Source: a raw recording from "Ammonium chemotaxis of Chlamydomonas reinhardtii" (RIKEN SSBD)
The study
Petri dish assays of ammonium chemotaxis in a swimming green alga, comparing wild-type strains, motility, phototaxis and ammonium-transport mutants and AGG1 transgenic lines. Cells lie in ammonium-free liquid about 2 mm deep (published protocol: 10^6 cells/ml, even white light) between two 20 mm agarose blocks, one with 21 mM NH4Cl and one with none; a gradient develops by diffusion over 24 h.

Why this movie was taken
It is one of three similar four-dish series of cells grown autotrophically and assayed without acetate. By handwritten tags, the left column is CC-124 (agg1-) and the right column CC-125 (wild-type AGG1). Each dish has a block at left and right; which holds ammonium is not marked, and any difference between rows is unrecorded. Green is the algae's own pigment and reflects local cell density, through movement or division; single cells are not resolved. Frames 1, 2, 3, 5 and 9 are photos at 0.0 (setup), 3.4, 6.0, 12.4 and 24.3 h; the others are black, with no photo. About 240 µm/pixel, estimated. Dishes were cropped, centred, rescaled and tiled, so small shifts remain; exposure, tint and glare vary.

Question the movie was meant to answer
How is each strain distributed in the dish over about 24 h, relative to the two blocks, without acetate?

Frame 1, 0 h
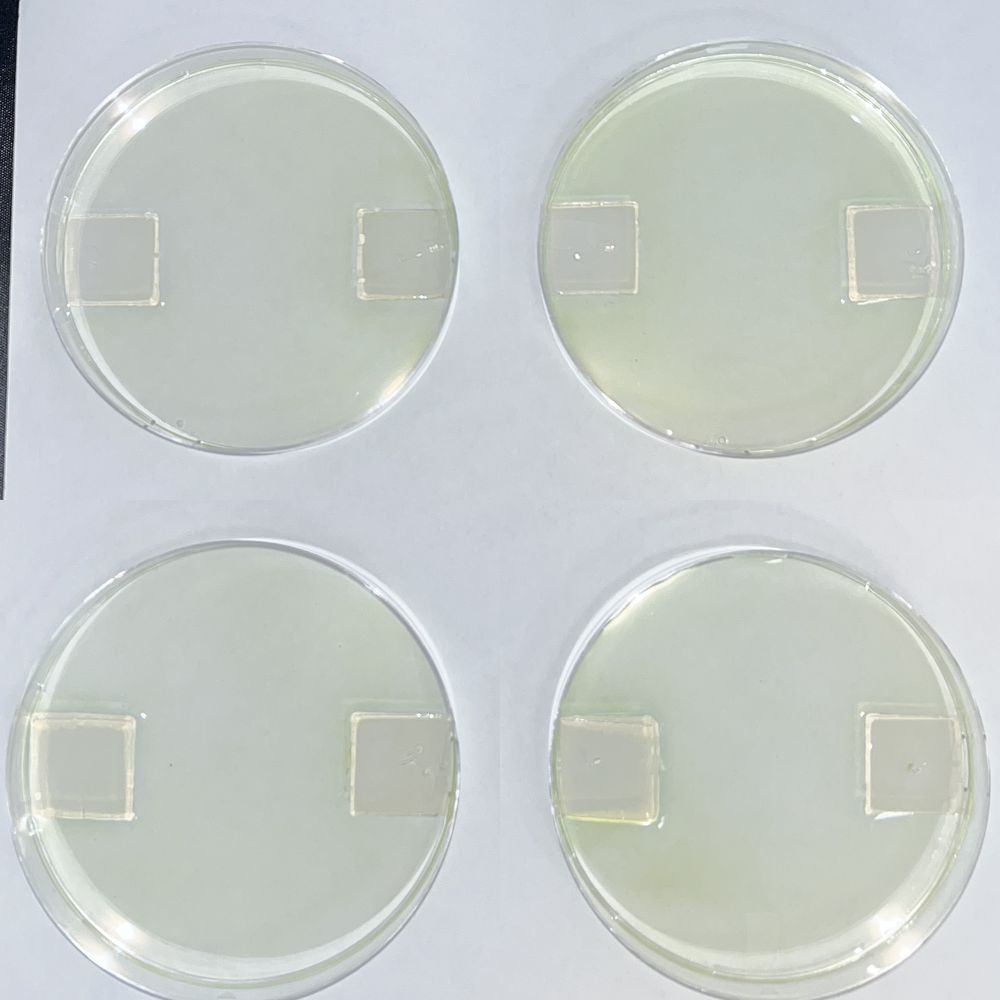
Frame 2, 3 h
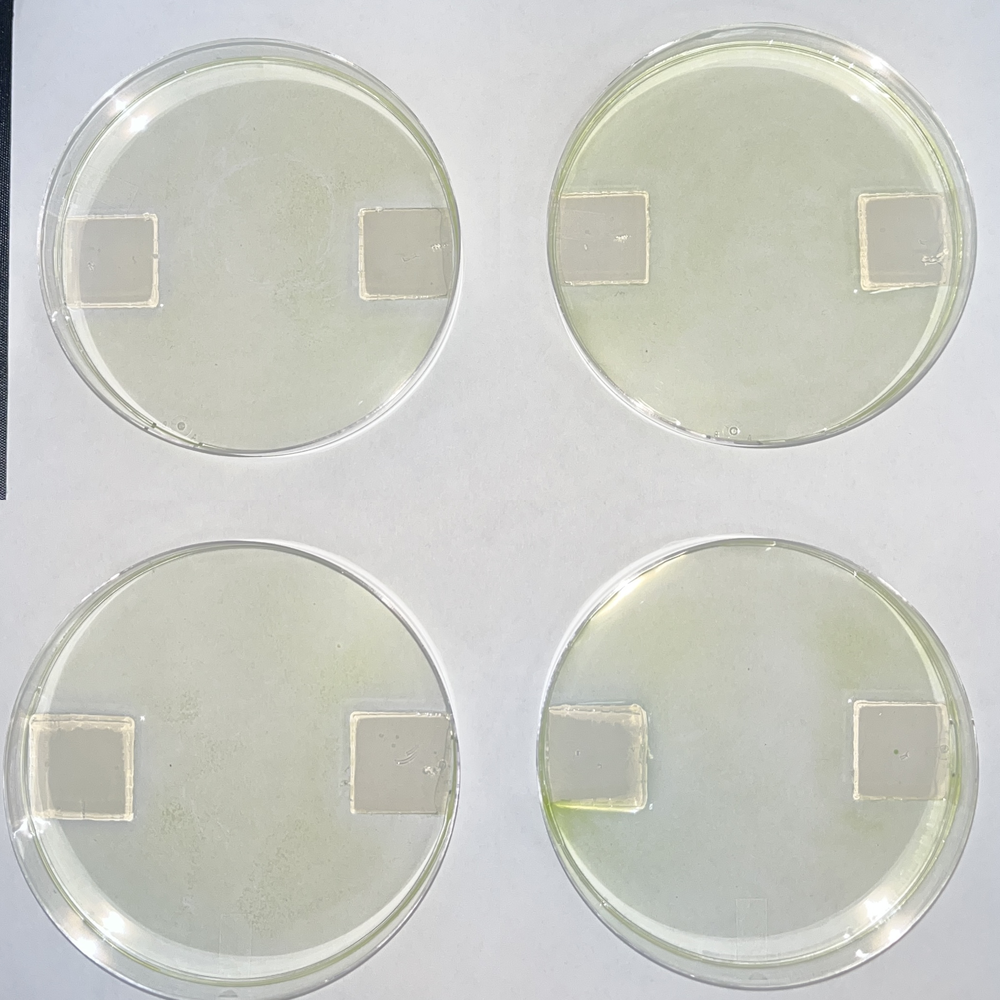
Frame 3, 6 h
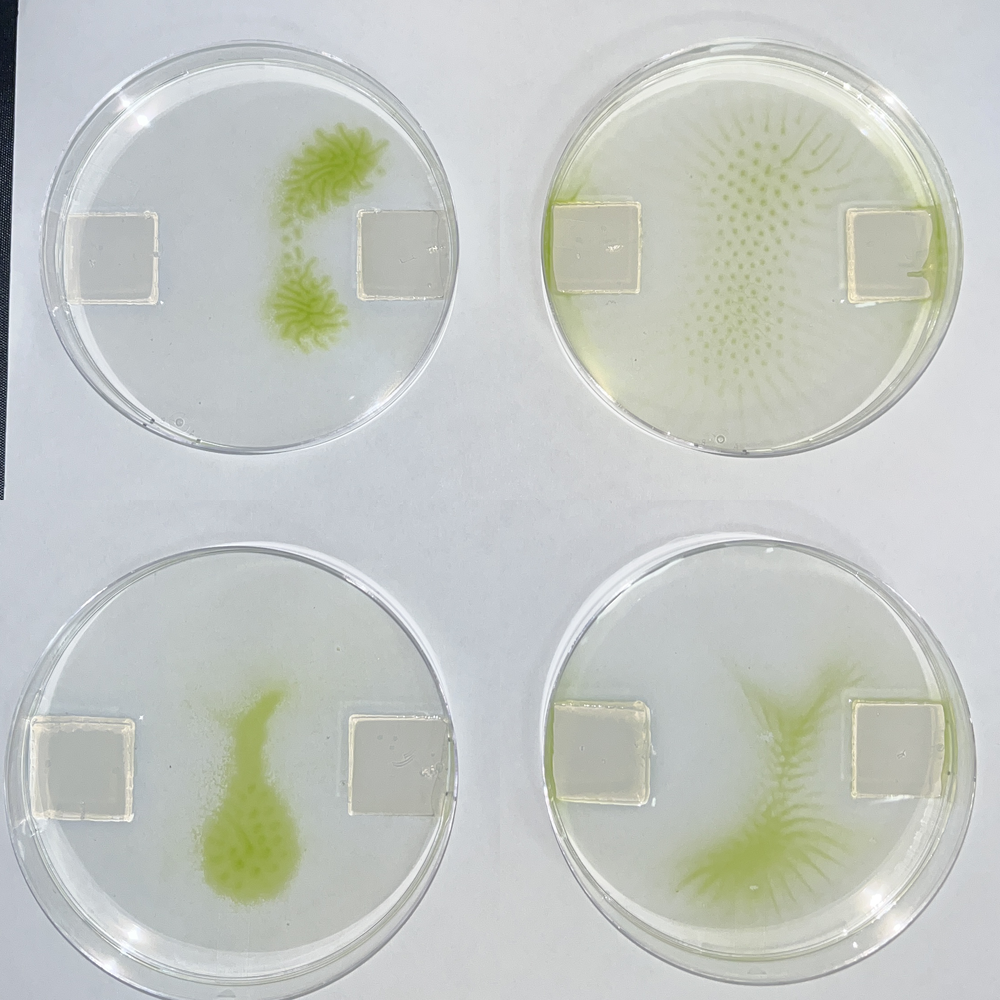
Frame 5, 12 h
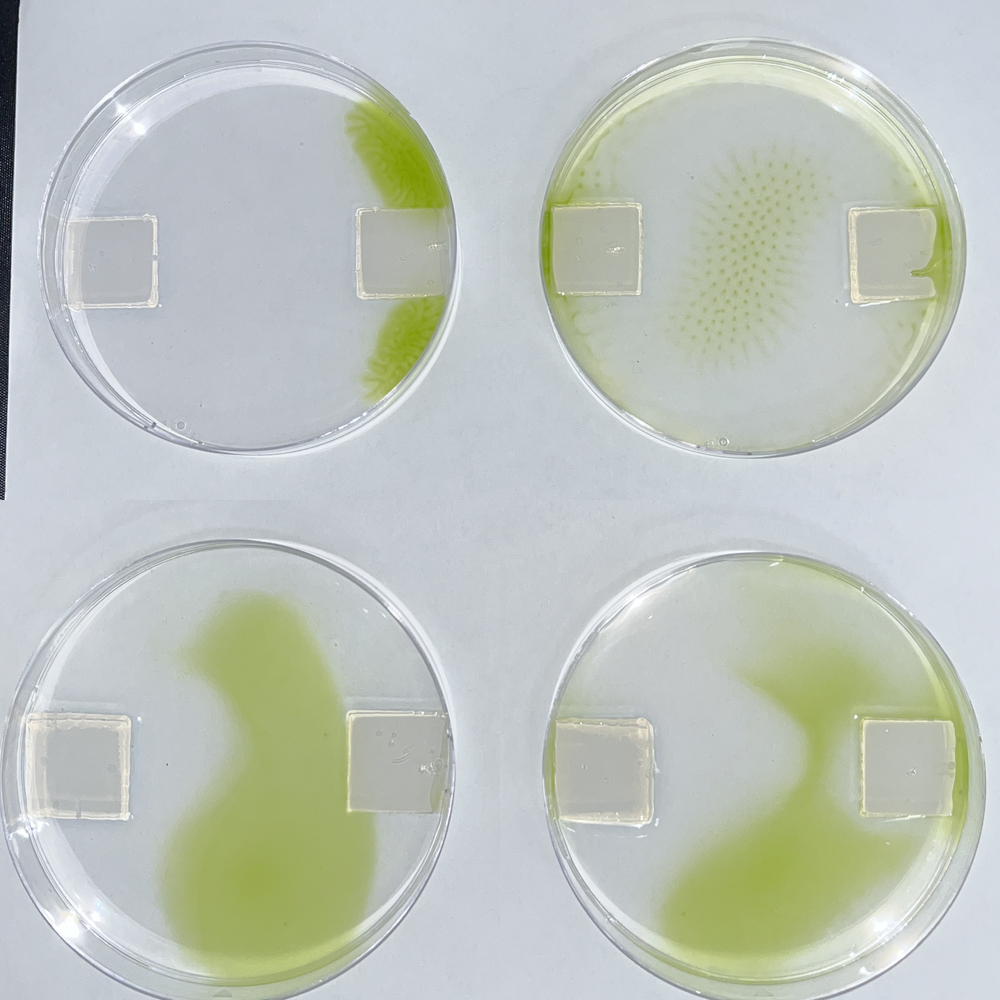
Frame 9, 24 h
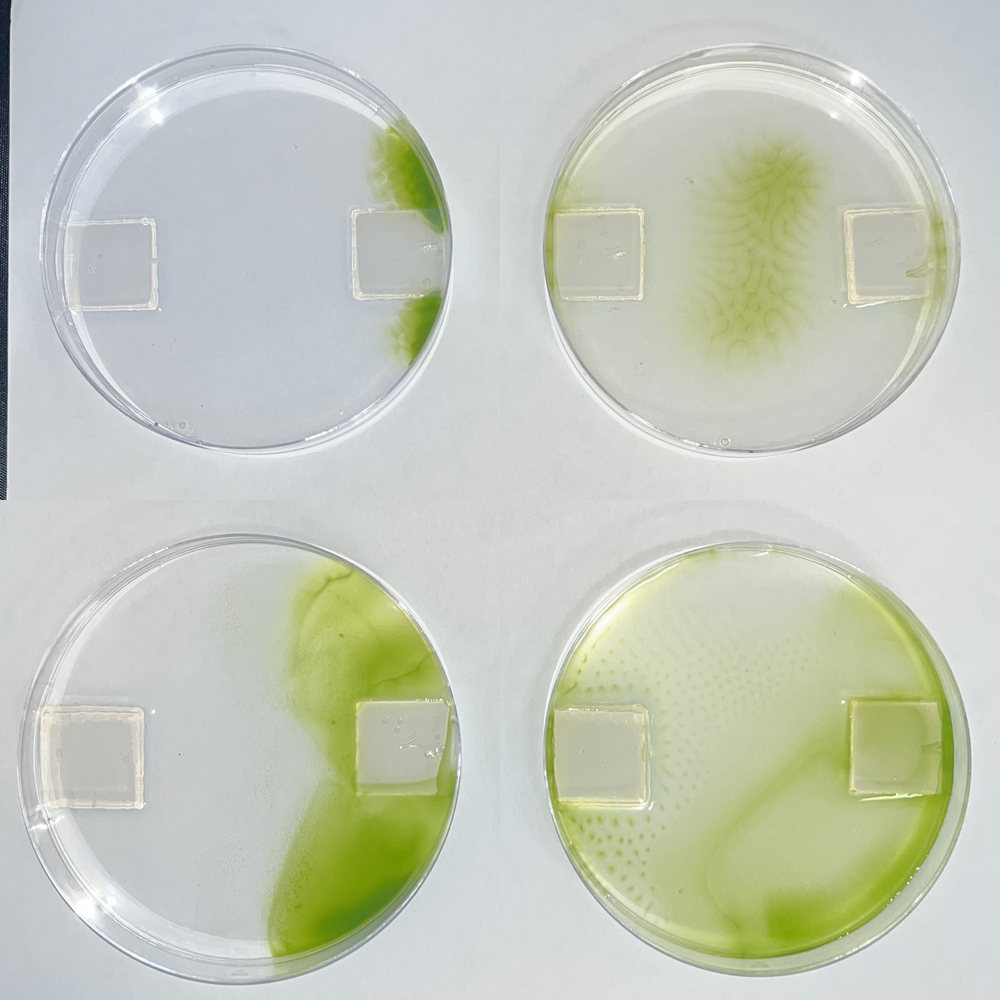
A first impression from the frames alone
Swarms extend across the block axis and are narrowed or split where they cross it. Seen: at 6 h upper CC-124 has two tufts joined by a thin chain of spots, upper CC-125 is a long field crossing the axis with a slight waist, lower CC-124 has a bulb and a narrow neck, and lower CC-125 is two lobes joined by a thin neck. At 24.3 h lower CC-124 is still pinched at the right block and upper CC-125 has two whorls, one on each side of the axis. Chemotaxis to one block would by itself favour accumulation on the axis. Inference: both blocks may disturb the field, for example by excluding cells, altering depth or surface flow, shading or scattering light, or releasing something unattractive at high concentration. The narrowing is weakest in upper CC-125.

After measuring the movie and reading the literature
Algal swarms often pinch between two agarose blocks
When swimming green algae gather between two agarose blocks, the crowd had a thin waist near the line joining the blocks at some time in 6 of 9 dishes, but no dish without blocks or with turned blocks was available to show whether the blocks are the cause.

No dish without blocks, or with blocks rotated under the same lamp, is available, so whether the blocks cause the pattern is untested. What is seen is this. Autotrophic Chlamydomonas, without acetate, gather into dense green swarms. In 9 of 12 dishes a swarm lies between the two agarose blocks, and in 6 of those 9 it has at some time a waist near the line joining them: 4 of 4 in this movie, 2 of 5 in the other two.

The first reader's list holds unevenly. Upper CC-124 at 6 h is nearly two swarms (dip 74%). Lower CC-125 has a clear neck at 6 and 12.4 h, gone by 24.3 h. Lower CC-124 is a bulb with a tail at 6 h and gains its waist later (24%, then 58%). Upper CC-125 has a weak waist at 6 h and its late whorls are mostly texture (11%). Upper CC-124 at 12-24 h is simply parted by the right block.

I added a test of direction. At about 6 h the deepest dip lies across the block axis, within 20 degrees, in 7 of 9 dishes, about 0.003 by chance; two of the nine were almost flat and one of the seven was shallow. By about 24 h only 1 of 9 fits. The waists are centred near the axis, but that test was post hoc, weakens when an omitted off-axis dip is included (p 0.007), and cannot separate the axis from the dish centre.

My best guess, a little under even odds, is that the blocks shape swarms formed by self-concentration and convection. The blocks are taller than the liquid is deep, and the authors' dye spread about 32 times faster than published diffusion, which they blame on image processing and I read as possible flow. Against this, three gap dishes lack a counted waist; one notch is 46 mm from the block it faces; and 7/27 lower CC-124 finally covers the axis and touches both blocks. Lamp geometry is a serious rival: all 6 lower-row swarms lie low in the dish and 4 of 6 upper-row swarms lie high, and it could also fix the orientation. Chance merging is less likely. Repulsion by ammonium cannot be tested because the source block is unmarked. Tiling may shift edges by a few pixels but cannot make notches of 40-140 px.

The nearest paper is the source, PMC10319813. It uses this series to say that autotrophic cells show no obvious ammonium response, and describes central gathering, but no waist in the parts I read; Fig. S6 probably displays it. Searches found none elsewhere. What remains new is a transient waist in 6 of 9 gap dishes, of unknown cause: a caution for this assay rather than a discovery.

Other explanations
1. Lamp and photo-box geometry, fixed relative to the block axis (~25%). For: at ~6 h all 6 of 6 lower-row dishes have their mass low (centroid dy +28 to +101 px) and 4 of 6 upper-row dishes have it high (the three wall dishes included), so position in the array matters; the paper says cells are heavily biased by light gradients. It would also give a fixed early orientation. Against: a one-sided bias does not by itself make a waist; the paper saw no light bias on moving the source block, at lower density and, by its stated default, with acetate. Untested here.
2. Chance meeting of two self-concentrating swarms with an unfilled bridge (~15%). For: 7/27 lower CC-124 is two lobes at 4 h, joined at 6 h, filled by 12 h; shapes vary; 3 of 9 have no waist. Against: early orientation in 7 of 9.
3. Avoidance of something released by the blocks, ammonium included (~10%). For: deeper notch on the right in several dishes. Against: source unmarked, notch side reverses, cells later touch the blocks.
4. Imaging: tiling, cropping or rescaling could move an edge by a few px and set the apparent centring, but cannot make notches of 40-140 px seen in successive photos. Five sparse photos could hide intermediate states. Rejected as the main cause (<5%).
5. Ammonium chemotaxis alone does not predict a minimum on the axis; the paper found no obvious response in this condition.

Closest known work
Nearest: PMC10319813 (opened), the source paper: same assay; reports central gathering, collective migration and no obvious autotrophic chemotaxis. Left as new: the early waist near the block axis, 6 of 9 gap dishes.
PMC11621555 (opened, passages): same assay family in narrow lanes described as flow-free; lanes 3 mm wide cannot show lateral splitting.
PMC13014229 (opened, passages): light-gathered Chlamydomonas drives convection rolls in shallow chambers; same organism and self-made flow; directional light, much denser cells, no agarose blocks, no waist.
PMC12806025 (opened, passages): bacterial bioconvection plume lattice with merging plumes, similar to the spots here; bacteria, oxygen-driven, no blocks.
PMC4844308 (not opened; search result only): light and nitrite chemotaxis in Chlamydomonas.
Searches in checks found no report of a swarm pinched on the line between two blocks.

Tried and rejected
First dip finder without flank limits gave meaningless dips at profile ends and in empty gaps; replaced by a check. Axial/perpendicular ratio shows elongation, not pinching. A fixed keep-out distance fails: gaps to the facing block run from ~7 px (touching) to ~190 px. My first position test left out off-axis dips; redone in a check and weaker. Orientation at 12-24 h goes against a lasting effect: several late frames have their deepest dip along the axis (7/11 lower CC-125 at 24.5 h 0.92 at 10 degrees; main lower CC-124 at 24.3 h 0.50 at 0 degrees). In wall dishes and main upper CC-124 after 6 h the gap holds only background, so dips there are not counted.

